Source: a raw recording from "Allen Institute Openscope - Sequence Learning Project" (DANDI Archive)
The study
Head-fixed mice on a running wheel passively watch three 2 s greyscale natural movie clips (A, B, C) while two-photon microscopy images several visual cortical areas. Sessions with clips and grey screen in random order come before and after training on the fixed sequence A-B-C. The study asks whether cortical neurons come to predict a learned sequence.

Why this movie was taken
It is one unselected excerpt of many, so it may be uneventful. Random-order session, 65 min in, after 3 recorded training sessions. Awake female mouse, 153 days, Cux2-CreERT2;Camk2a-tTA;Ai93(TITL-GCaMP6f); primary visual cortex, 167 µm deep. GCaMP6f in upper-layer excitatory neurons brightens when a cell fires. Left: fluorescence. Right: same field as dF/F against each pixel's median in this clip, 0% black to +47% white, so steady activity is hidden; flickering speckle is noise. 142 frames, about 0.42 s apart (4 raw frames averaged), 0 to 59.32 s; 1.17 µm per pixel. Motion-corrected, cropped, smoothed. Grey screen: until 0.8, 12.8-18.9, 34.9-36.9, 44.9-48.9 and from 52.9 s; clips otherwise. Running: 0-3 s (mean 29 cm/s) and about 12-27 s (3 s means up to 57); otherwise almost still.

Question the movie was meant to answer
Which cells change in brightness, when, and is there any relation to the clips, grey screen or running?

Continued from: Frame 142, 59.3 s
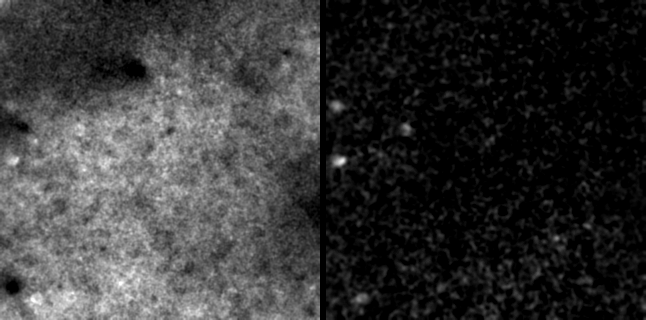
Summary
Excitatory layer 2/3 neurons of visual cortex combine visual input with local, feedback and neuromodulatory signals. GCaMP6f reports their spiking as delayed calcium flashes. Firing stayed sparse throughout, with a few somata strong at once, and the active set often changed within one or two frame intervals. Single cells were not random, however: they returned in fixed orders. A soma by the round vessel, usually with a partner across the field, fired about 1 s into a presentation and the cell by the shaded band about 0.8 s later (18.1-18.9, 24.0-24.8, 26.1-26.9, 27.8-28.6, 42.1-42.9 s and weakly 48.0-48.8 s). A second series ran at 0.0-1.3, 13.9-15.6 and 34.1-35.3 s. A ring-shaped soma preceded a mid-field and an edge soma at 9.3-10.1 and 51.3-52.2 s. About five strong and several weaker cells fired at 13.5 s with a 7% background rise. Other cells held plateaus, such as a pair at 21.5-23.1 s and the ring soma at 38.3-40.0 s.

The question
Individual cells brighten mostly for one or two frames (48 of 70 strong events), and many do so at a fixed time in a particular clip. The same field filmed in training a week earlier shows the first order in clip B, the second in C and the third in A. Clip identity read from those training responses does not match the listed sequence (7 of 20 clips) but matches it 22 s later (14 of 14), while two other recordings of the dataset fit their lists without an offset. The listed clip and grey times of this recording are therefore probably about 22 s early, and strong cells in "grey" at 14.3, 18.1 and 54.3 s were probably answering clips. With the list moved, grey is not quieter than clips. New clips recruit few cells at onset. Running shows no consistent effect (about 2.1 cells active against 1.8), but its times could share the offset. Prediction of the trained order cannot be tested here.

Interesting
1. Sparse cells tile each clip: different somata mark about 0.4, 1 and 1.8 s, and several kept their clip and time over a week. In other work a small set of highly responsive V1 neurons represents a natural image reliably [PMC7018721]. I am confident of the recurrence; the 22 s offset is an inference. Check the stimulus clock against the raw synchronisation record.

2. All seven strong events lasting four frames or more in the part that can be realigned (after 20.8 s) began in presumed grey, for example at 21.5, 37.4 and 38.3 s, against none of 25 in clips. Without changing images, ongoing cortical input may sustain single cells, whereas clip features pass quickly. Confidence is moderate, from few cells. Test it in long grey periods.

3. The burst at 13.5 s came early in a presentation that was probably clip C, which later showings of C did not repeat, and near a listed running onset. Arousal or running gain is plausible, since locomotion raises pyramidal responses in V1 in other work [PMC5030095]; mismatch after loss of the image is not supported. Confidence is low, from one event. Compare many clip C showings with and without running onset.

